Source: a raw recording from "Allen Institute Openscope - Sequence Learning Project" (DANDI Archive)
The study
Head-fixed mice on a running wheel passively watch three 2 s greyscale natural movie clips (A, B, C) while two-photon microscopy images several visual cortical areas. Sessions with clips and grey screen in random order come before and after training on the fixed sequence A-B-C. The study asks whether cortical neurons come to predict a learned sequence.

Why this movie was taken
It is one unselected excerpt of many, so it may be uneventful. Random-order session, 65 min in, after 3 recorded training sessions. Awake female mouse, 153 days, Cux2-CreERT2;Camk2a-tTA;Ai93(TITL-GCaMP6f); primary visual cortex, 167 µm deep. GCaMP6f in upper-layer excitatory neurons brightens when a cell fires. Left: fluorescence. Right: same field as dF/F against each pixel's median in this clip, 0% black to +47% white, so steady activity is hidden; flickering speckle is noise. 142 frames, about 0.42 s apart (4 raw frames averaged), 0 to 59.32 s; 1.17 µm per pixel. Motion-corrected, cropped, smoothed. Grey screen: until 0.8, 12.8-18.9, 34.9-36.9, 44.9-48.9 and from 52.9 s; clips otherwise. Running: 0-3 s (mean 29 cm/s) and about 12-27 s (3 s means up to 57); otherwise almost still.

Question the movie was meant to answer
Which cells change in brightness, when, and is there any relation to the clips, grey screen or running?

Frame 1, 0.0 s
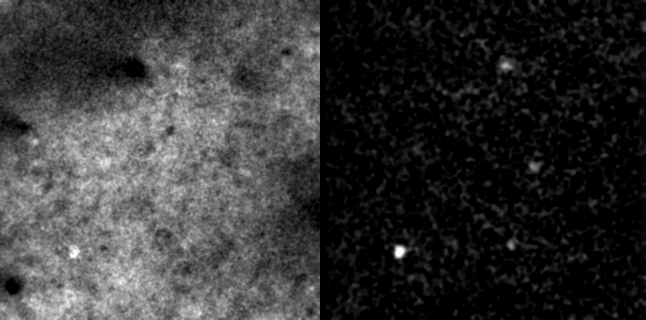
The tissue is upper layer 2/3 of primary visual cortex in an awake mouse, where Cux2-lineage excitatory neurons express GCaMP6f. Thalamic input, relayed largely through layer 4, drives these pyramidal cells, while local inhibition keeps firing sparse and feedback and neuromodulators adjust their gain. When a cell spikes, calcium enters through voltage-gated channels, binds the sensor and brightens it, then is cleared over several hundred milliseconds, so each flash is a delayed, smoothed report of firing. The even haze between somata is probably labelled dendrites and axons; the dark round gaps and the broad shaded band are most likely blood vessels, which lack sensor and shadow the tissue below.

The experiment asks whether neurons come to predict trained clip order. Here the order is random, so this excerpt can mainly show responses to clips, grey screen or running.

Right now the mouse is running, the screen is listed as grey, and the network is sparsely active. One compact, soma-sized source is far above its own median, three others are weakly raised, and the rest show only noise. The strong cell was probably firing just before or during this frame. In a training session a week earlier the same cell fired only in clip C, about 1 s after it began, and this frame is 1.2 s into a presentation. A visual response is therefore plausible despite the listed grey, though running or spontaneous input could also explain it; steadily active cells would be hidden in dF/F.

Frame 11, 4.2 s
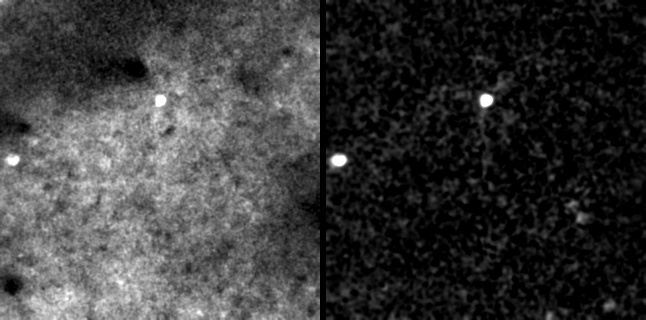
Different layer 2/3 neurons fire in turn as one presentation gives way to the next and the mouse then stops running. The cell that was strong at the start has faded almost to baseline by 0.8 s, as expected when firing stops and GCaMP6f releases its calcium, and a neighbour rises moderately as it fades. During the next two seconds only a few sources rise, weakly or moderately, so neither a new presentation nor running recruits the visible population broadly.

Stronger responses come later. A cell within the vessel-shaded region starts rising at 2.9 s, peaks near 3.4 s and is gone by 4.2 s, suggesting a short burst. A cell at the lateral edge of the field climbs from 3.4 to 4.2 s, so it probably kept firing, and another beside the large vessel now flashes, with a faint thread below it that may be its dendrite.

If 2 s clips run back to back, a new one began near 2.8 s, so selective visual drive is plausible. Running ended at about 3 s, however, leaving the two confounded.

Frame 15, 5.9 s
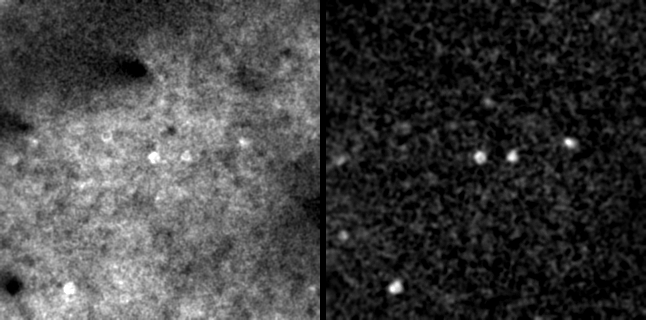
One small set of layer 2/3 neurons fades out and a different set fires, while the mouse sits almost still and clips continue. The cell beside the large vessel stays strong to 4.6 s, then declines stepwise and is still moderately raised at 5.5 s; the lateral-edge cell stays strong to 5.0 s and is likewise moderate at 5.5 s. Calcium from one brief burst would clear faster, so both probably kept firing at a falling rate. A cell at the opposite border of the field is strong at 4.6-5.0 s and another flashes briefly at 4.6 s.

By 5.9 s four other somata have brightened together within one frame interval: three across the middle of the field and one far from them. Some look faintly ring-shaped, as expected when the sensor is excluded from the nucleus. Near-simultaneous onset in scattered cells suggests shared input, perhaps a feature about 1 s into a clip if one began near 4.8 s. In a training session a week earlier the far cell fired about 1 s into clip B, which fits, though the other three are untested. Running cannot explain this onset, but spontaneous coactivity could; a repeat of the same clip would be the test.

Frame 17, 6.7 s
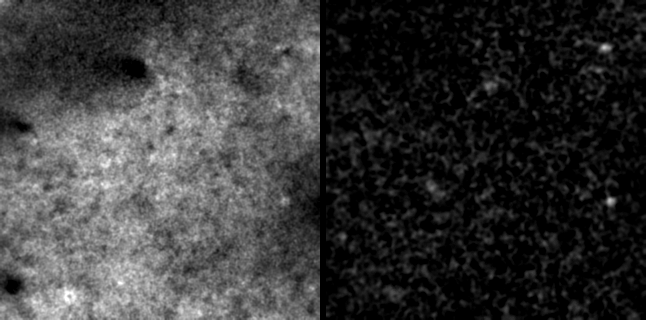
The four neurons that fired together stop together, and a smaller, weaker set takes over while the mouse stays nearly still during clips. All four sources fall from strong to near baseline within one frame interval, by 6.3 s. GCaMP6f clears brief calcium loads this fast, so each cell probably fired only a short burst. Their shared onset and offset strengthens the case for common input; the vessels keep their outlines, which argues against a large focus shift.

At 6.3 s a mid-field cell flashes and is gone by 6.7 s. One far source is weakly raised only at 6.3 s; by 6.7 s a different cell about 35 µm away, beside a small vessel, and another beside the lateral vessel have appeared. A dimmer, diffuse patch lingers, perhaps dendrites or an out-of-focus soma. One silenced cell still shows a ring in raw fluorescence, which is resting sensor around its nucleus rather than firing.

If clips run back to back, this turnover falls within one clip, consistent with cells following its changing content, though spontaneous activity remains possible.

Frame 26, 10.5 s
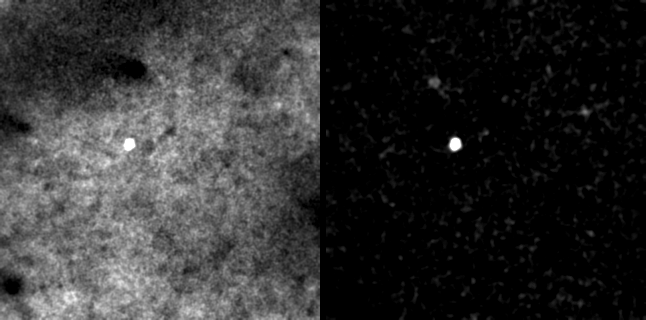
Activity in layer 2/3 passes from many weak responders through near silence to a few very strong ones, while the mouse stays almost still. The cell beside the small vessel peaks at 7.2 s. At 7.6 s roughly ten scattered neurons are modestly raised; by 8.0 s two clear sources remain, one a ring-shaped soma, and by 8.4 s only a trace of one cell persists. Clips were still playing, so visual stimulation alone does not keep this population active.

At 8.8-9.3 s the small-vessel cell fires again, more strongly, and at 9.3-9.7 s a ring-shaped soma bordering the shaded band joins. By 10.1 s both have nearly faded. A mid-field soma now exceeds the display range, as it still does at 10.5 s, probably from intense or repeated spiking, whereas a cell at the field's edge is bright only at 10.1 s.

In a training session a week earlier the small-vessel cell fired as clip C ended, the ring soma early in clip A and the mid-field soma about 1 s into A. The same order here, with a new presentation at about 8.8 s, is best explained by clip A following C and driving cells tuned to successive features; spontaneous bursts would be unlikely to copy it.

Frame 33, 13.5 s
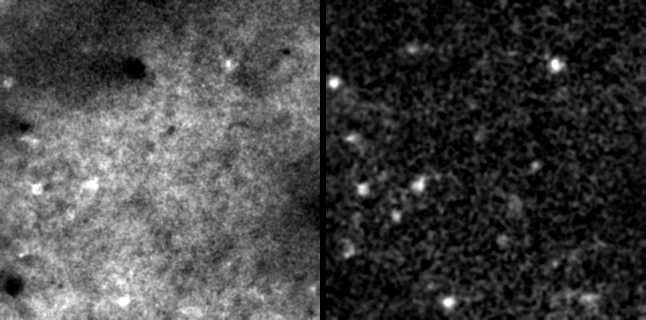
Layer 2/3 goes from near silence to firing in many scattered cells just after a presentation boundary listed as clip to grey, with the mouse newly running. The intense mid-field soma falls to a moderate level by 10.9 s and is gone by 11.4 s, so its firing had probably stopped by about 10.5 s. Another soma takes over at 10.9-11.4 s, and almost none are active at 11.8 s.

Running is listed from near 12 s, yet at 12.6-13.0 s only one strong cell, near the field's edge beyond the shaded band, is active. In a training session a week earlier this cell fired at the end of clip B, so here it probably reports the closing images of B. Two other cells rise faintly at 13.0 s, and by 13.5 s about five somata are strong and several more weak, while the edge cell has stopped. The background also rises by about 7% in that one interval, perhaps neuropil activity or running-related tissue movement.

The timing suits a response to the stimulus change, but running-related gain, which can build over a second or more, is equally plausible. Later boundaries while the mouse is still could separate them.

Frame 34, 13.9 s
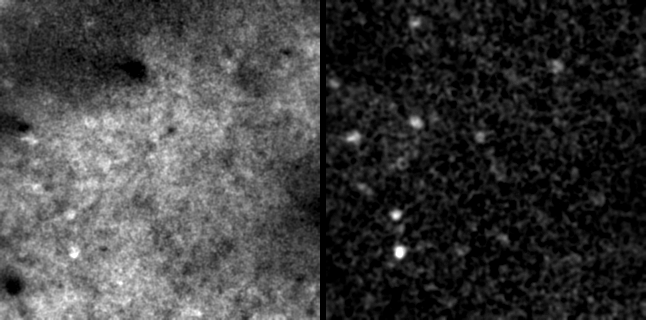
The cells of the scattered burst were mostly transient, and layer 2/3 now hands over to a partly different set while the mouse keeps running. Of the five strong somata at 13.5 s, two are back at baseline by 13.9 s and three keep only a weak remnant, so each probably fired a short burst. Two neurons beside them persist: one has brightened and one near the vessel at the field's side holds or rises slightly. The soma that is now the strongest was silent one frame earlier, but it is the cell that was strong when the excerpt began, and others appear moderately.

Because running continues, locomotion alone does not hold the first group active. The dominant soma fires about 1.1 s after a presentation boundary, as it did at 0.0 s, and in a training session a week earlier it fired about 1 s into clip C and in no other clip. Although grey is listed, clip C was therefore probably on the screen, and a visual response is likelier than undriven cortical activity. The large vessel's outline changes slightly, so small tissue movement may contribute to the weaker changes, and perhaps to the background rise, which is now subsiding.

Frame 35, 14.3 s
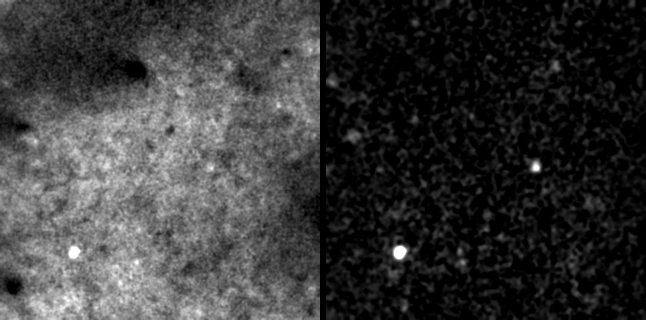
Layer 2/3 activity narrows to two strongly active neurons while the mouse is still running. The soma that was strongest at 13.9 s brightens further, exceeds the display range and now dominates the raw fluorescence too. GCaMP6f normally peaks within about 100 ms of a spike, so this cell probably kept firing past 13.9 s or began its burst late in that frame. Its brighter neighbour drops almost to baseline in the same interval, so the two did not share a sustained drive. The cell near the vessel at the field's side leaves only a weak remnant, while a soma across the field, silent one frame earlier, switches on.

That second soma was also weakly active beside the first at 0.0 s, so the same pair recurs at the same time within a presentation. The scattered firing has largely ended by 1.5 s after the boundary, which weakens the idea that running alone sustains broad recruitment. Because the dominant cell preferred this moment of clip C in training, the pair probably shares visual drive despite the listed grey, with inhibition keeping the rest quiet, though the frames cannot show inhibition.

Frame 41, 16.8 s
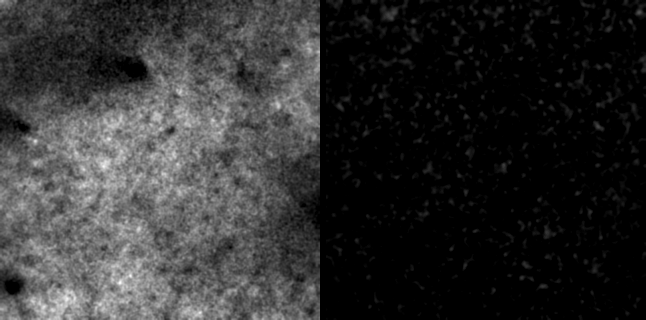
Layer 2/3 passes through one more brief round of firing and then falls silent for more than a second, although the mouse is still running. The dominant soma drops by 14.7 s and is nearly at baseline by 15.1 s, so its burst had ended, while a close pair of sources near it rises moderately and fades. At 15.1 s two somata at the far edge of the field, one of them in the vessel-shaded region, fire strongly together and a few others moderately; only a few remain at 15.6 s, and almost none from 16.0 s.

This order is not new: the dominant soma, then one of the nearby pair, then the two far-edge cells also followed one another, more weakly, over the first 1.3 s of the excerpt. In training the first two fired in sequence through clip C and the far-edge pair sometimes near its end, so a repeated clip probably drove the series, although grey is listed. Running alone does not keep these neurons active, and the silence may mark a grey presentation or images that excite few of them.

The background also sinks below its median from about 15.6 s. Reduced neuropil activity is one explanation, but running-related vessel dilation, which lets blood absorb more light, or a slight focus shift could do the same and hide weak responses, though hardly strong bursts.

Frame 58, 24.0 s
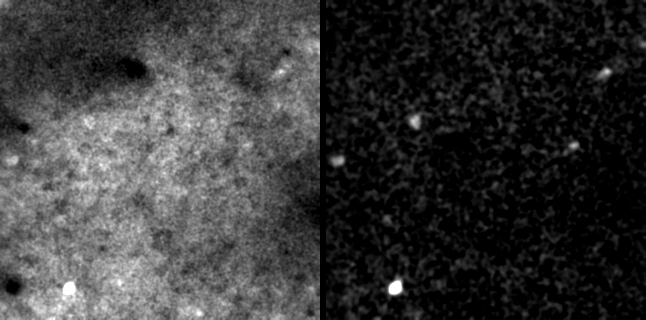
Layer 2/3 stays sparse across the listed return of the clips, and a few neurons carry nearly all the strong activity while the mouse keeps running. At 17.7-18.5 s one soma near the round vessel is strong, and at 18.9 s, as it fades, the cell near the shaded band exceeds the display range. In training these two fired in the same order, about 1 s into clip B and at its end, so B was probably showing although grey is listed. At 19.4 s only a weak remnant and little else is visible, so a new clip does not recruit the population broadly.

At 20.6 s a neighbour of the early clip-C cell flashes, and from 21.5 to 23.1 s two other somata are strong in every frame. Their plateau outlasts a presentation boundary near 22.9 s, which points to sustained or ongoing drive rather than to one clip feature. By 24.0 s one is at baseline and the lateral-edge cell is reduced, while the soma from 18.1 s fires again, 1.1 s after a boundary, with several moderate cells. Firing at the same point of two presentations favours visual drive over running.

The background recovers by 18.1 s and sinks again at 20.2 s despite continued running, so small tissue movement or fluctuating blood absorption and neuropil are likelier than steady dilation.

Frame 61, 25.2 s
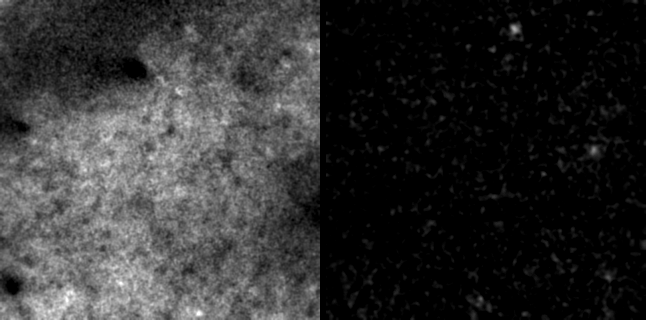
Firing in layer 2/3 passes from one persistent neuron to a short burst in another, then nearly stops, while the mouse keeps running during clips. The soma beside the round vessel still exceeds the display range at 24.4 s and leaves only a weak remnant at 24.8 s. It outlasts its moderate companions, which are weak or gone by 24.4 s, so it probably kept firing after they stopped.

At 24.8 s the cell by the shaded vessel band, silent in the preceding frames, fires strongly with two weaker cells elsewhere; by 25.2 s it has faded sharply. The same handover took place between 18.1 and 18.9 s, again with the first soma about 1 s into a presentation and the second at its end. Because both cells kept these times within clip B during training, the repeat is best explained by a second showing of B. The quiet frame is about 0.3 s into the next presentation, so clip onset again recruits few cells.

The background also falls at 25.2 s and raw texture weakens, so a slight focus shift or reduced neuropil signal may contribute and could hide weak responses.

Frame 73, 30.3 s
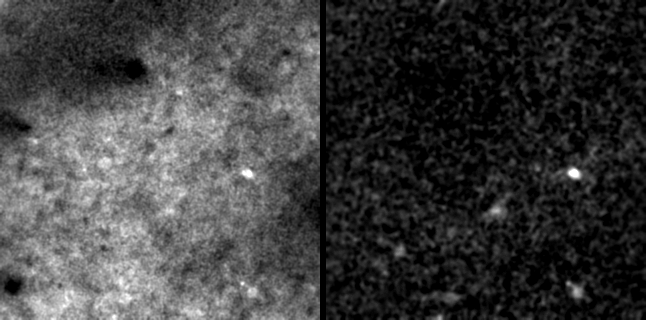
A few layer 2/3 neurons repeat an ordered pattern while most stay quiet, and they do so across the change from running to stillness near 27 s. At 26.1 s a soma beside the round vessel and one far across the field both exceed the display range, and the cell by the shaded band follows at 26.9 s. The pair is active together again at 27.8 s, and the band cell again at 28.6-29.0 s.

With the handover just before, this is the third successive presentation in which the pair fires about 1 s in and the band cell 0.8 s later, at the end. In training all three cells kept these times within clip B, so three showings of B in a row are the likeliest drive, each group following a different part of the clip. The round-vessel soma reaches a similar peak at 28.2 s with the mouse still, while its partner is clearly weaker, so loss of running gain is not a shared effect and adaptation or trial variability may contribute.

No clear soma is active at 29.4 s. By 30.3 s another soma fires strongly with several weaker sources, one diffuse, perhaps dendritic. The background also rises above its median, possibly from neuropil activity or blood and tissue recovery after running.

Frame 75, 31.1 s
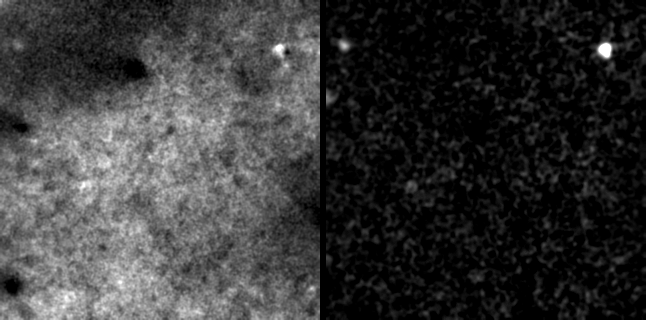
Layer 2/3 activity turns over completely within two frame intervals while the mouse is almost still and clips play. The strong soma and its weaker companions from 30.3 s are all near baseline by 30.7 s, so each probably fired only briefly. Other scattered sources are then weakly to moderately raised, and they too have faded by 31.1 s.

The new dominant cell, a soma beside a small vessel, is faintly raised at 30.7 s and exceeds the display range at 31.1 s, where it also stands out in raw fluorescence. A cell in the vessel-shaded region rises moderately with it, and two others only weakly.

If clips run back to back, a new one began near 30.9 s, but the faint earlier rise and the calcium lag favour input from the end of the previous clip. The same soma was active around 7 and 9 s, each time near a boundary, and in training it fired as clip C ended. The most prominent source of 30.7 s fired late in C in training too, so a late-C response is the likeliest reading. Running cannot explain the turnover. The background has also fallen back since 30.3 s, so that rise was brief.

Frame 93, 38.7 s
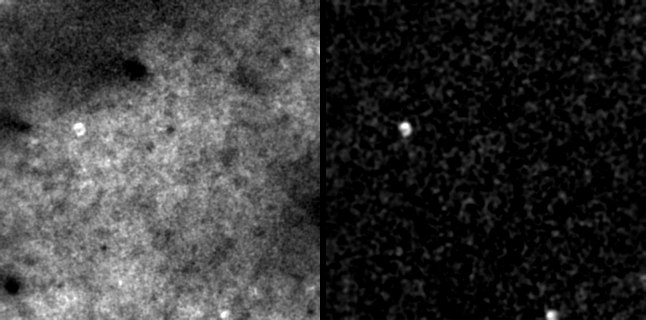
Clip-timed firing gives way to longer single-cell plateaus in layer 2/3 while the mouse stays almost still. At 32.0 s one cell is strong and the soma that opened the excerpt moderate; that soma exceeds the display range at 34.1 s, its neighbour follows at 34.5 s and the small-vessel cell at 34.9 s. In training these cells kept the same order through clip C and its end, so C probably played twice here.

At 35.3 s, about 0.4 s after the listed start of grey, two somata are strong, one moderate and several weak, and the background is slightly raised. This is a smaller version of the scattered burst at 13.5 s, so a response to a stimulus change can occur without running, though only two cells are strong. One soma flashes at 35.8 s and fades through 36.2 s, and another is strong at 37.0 s.

A cell at the field's edge responds at 33.7 s, and a different one stays strong from 37.4 to 38.7 s, longer than one calcium transient, so it probably kept spiking. From 38.3 s the ring-shaped soma of 9.3 s is also strong, its nucleus excluding sensor. Such plateaus fit sustained or ongoing drive better than a passing image feature.

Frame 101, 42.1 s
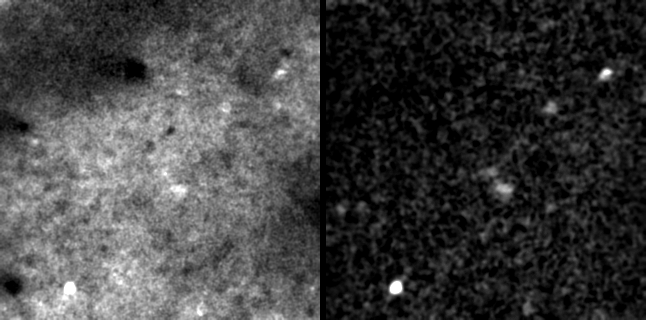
Layer 2/3 passes through overlapping groups of active neurons, not one shared volley, while the mouse stays almost still. The ring-shaped soma stays strong at 39.5 s, still shows clearly at 40.0 s and fades by 40.8 s. That is too long for calcium left from one brief burst, so it probably kept spiking. The edge cell that fired beside it at 38.7 s has fallen to a weak level by 39.1 s.

From 39.5 to 40.8 s many scattered somata take turns, two starting at 39.5 s and three at 40.8 s. One mid-field cell dims and then partly recovers, suggesting renewed spikes, while a different edge cell exceeds the display range at 40.4-40.8 s. Only one strong source remains at 41.7 s. It persists at 42.1 s as a faintly raised soma exceeds the display range and several new cells brighten moderately.

The ring soma's activity spans a boundary near 38.9 s, which fits sustained or ongoing input better than selectivity for a single feature. The pair of 41.7-42.1 s, by contrast, is the one that fired together at 24.0, 26.1 and 27.8 s, again about 1 s into a presentation. In training both cells fired there in clip B, so visual drive is the likeliest cause; running cannot explain it.

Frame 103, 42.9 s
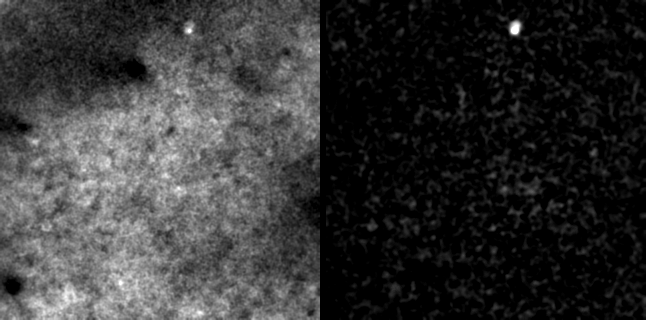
Layer 2/3 drops from several active neurons to one as a clip boundary approaches, while the mouse stays almost still. By 42.5 s most of the cells active at 42.1 s have faded to weak remnants or baseline. The dominant soma, still strong but dimmer, is at baseline by 42.9 s, a stepwise fall that suggests its firing was ending and calcium was being cleared. A mid-field neighbour and a lateral-edge cell are only moderately or weakly raised at 42.5 s and then weak or gone.

At 42.9 s the soma bordering the shaded vessel band, silent one frame earlier, fires strongly, alone apart from weak remnants. It lies exactly where the band cell flashed at 18.9, 24.8, 26.9 and 28.6 s, and each time it followed the dominant soma's burst by about 0.8 s at the end of a presentation. In training both cells fired in this order in clip B. Late-B input is therefore the likeliest drive, with successive cells following successive parts of the clip; a direct effect of one cell on the other is not needed.

The background also sinks, perhaps from reduced neuropil activity or a slight focus shift, and could hide weak responders.

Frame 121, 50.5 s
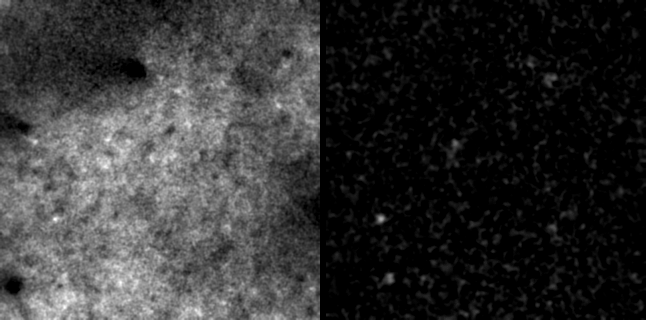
Layer 2/3 stays very sparse across presentations listed as clip, grey and clip again, with the mouse almost still. At 43.3-43.8 s the ring-shaped soma bordering the shaded band is again strong, soon after a new presentation, as it was at 9.3 s; in training it fired early in clip A. At 43.8-44.2 s a mid-field soma is moderately active. It lies far from the small-vessel cell of 31.1 and 34.9 s, so that cell does not fire again here.

At 45.4 s, about 0.5 s into listed grey, only a ring-shaped soma at the field's lateral edge fires strongly, and the scattered burst of 13.5 s does not recur.

At 48.0 s two cells are moderate, one of them the round-vessel soma, and at 48.8 s the band cell follows. This is the order seen in five earlier presentations, including 18.1-18.9 s, and that of clip B in training. Grey is listed, but ongoing activity would hardly keep both the order and the timing, so B was probably showing. At 49.2 s none stands out, and by 50.5 s only a few sources rise weakly to moderately, so a new presentation again recruits little.

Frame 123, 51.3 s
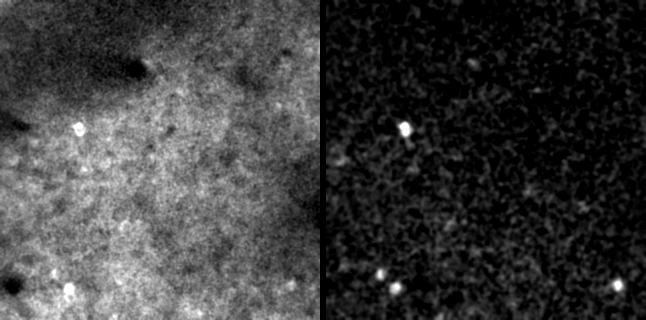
Layer 2/3 goes from near silence to strong firing in four scattered neurons within one frame interval, just after a likely clip boundary, while the mouse stays almost still. The weak sources of 50.5 s have faded by 50.9 s. At 51.3 s a soma bordering the shaded vessel band exceeds the display range, with a faint extension that may be its proximal dendrite. Two neighbours near the round vessel and a cell far across the field are also strong.

The band-bordering soma is not the one that fired at 42.9 s. It is the ring-shaped soma of 9.3, 38.3-40.0 and 43.3 s, and it now fires about 0.4 s into a presentation for the third time. In training it fired early in clip A, so early-A features probably drive it. One of the two neighbours is the soma that usually fires about 1 s into clip B, here off that schedule, so its coactivity may be spontaneous or reflect other input. Running cannot explain the onset.

The background also rises slightly, perhaps from neuropil activity. Vessel outlines shift a little, so small tissue movement may contribute, though hardly to the strong somata.

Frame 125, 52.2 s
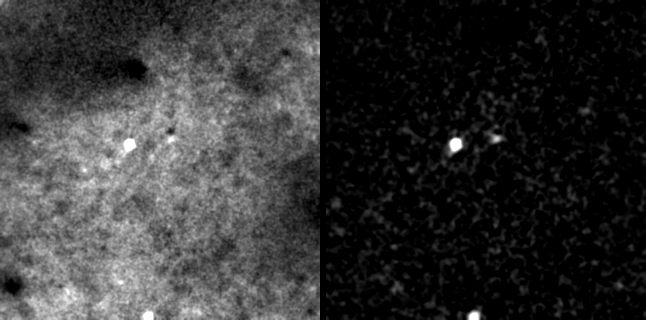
The layer 2/3 cells that fired together early in the clip stop, and a different small set takes over while the mouse stays almost still. By 51.7 s the far cell is weak and the two neighbours by the round vessel have dropped to moderate levels. The soma bordering the shaded band remains clear but dimmer, so it probably fired longer or carried a larger calcium load. All four are near baseline by 52.2 s, so a shared onset did not mean equally long responses.

A source beside a small vessel appears at 51.7 s and persists. At 52.2 s a mid-field soma exceeds the display range and another at the field's edge fires strongly, both from near baseline one frame earlier.

These two are the cells that fired together at 10.1 s, and both times they followed the ring-shaped soma by about 0.8 s within one presentation. The mid-field source was also active just after the ring soma at 43.8-44.2 s. In training the ring, mid-field and edge somata fired in the same order in clip A. The turnover therefore most likely follows that clip's changing images, each cell answering its own part of it, rather than spontaneous bursts. The small vessel also sharpens, so a slight focus shift may contribute to the moderate source beside it.

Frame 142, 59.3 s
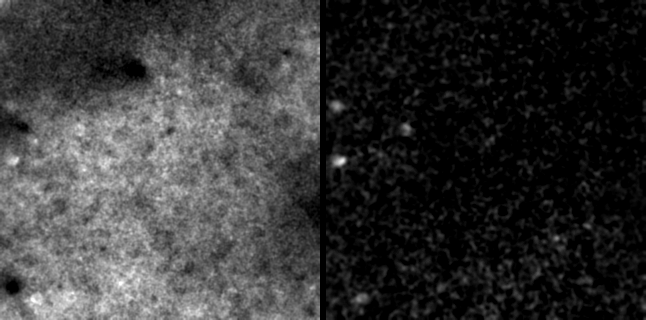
Layer 2/3 again quietens briefly and then fires sparsely while the mouse stays almost still and grey is listed. The strong mid-field soma of 52.2 s is dimmer but clear at 53.0 s and at baseline by 53.4 s, when no soma stands out.

At 54.3 s the round-vessel soma exceeds the display range, and at 54.7 s the band cell appears weakly among other weak sources. This is their usual order, 1.4 s and more into a presentation, and that of clip B in training. Near 56.4-57.2 s the soma that opened the excerpt, its neighbour and the small-vessel cell rise weakly in the order they kept through clip C. The listed grey is thus again doubtful, and this stretch is no clean test of a response to clip offset. At 58.1 s a lateral-edge soma fires strongly; at 59.3 s it remains clear but dimmer, so it probably fired again or continued, as in its plateau at 21.5-23.1 s.

The background rises by 54.7 s and sinks by 55.5 s, so running is not required for such swings; neuropil activity, blood or focus could contribute.

Across the excerpt firing is sparse, yet the same cells return in fixed orders at fixed times within 2 s presentations. These orders match the clips of the training session, not the listed clip and grey times, which appear about 22 s too early. Running has no consistent effect.

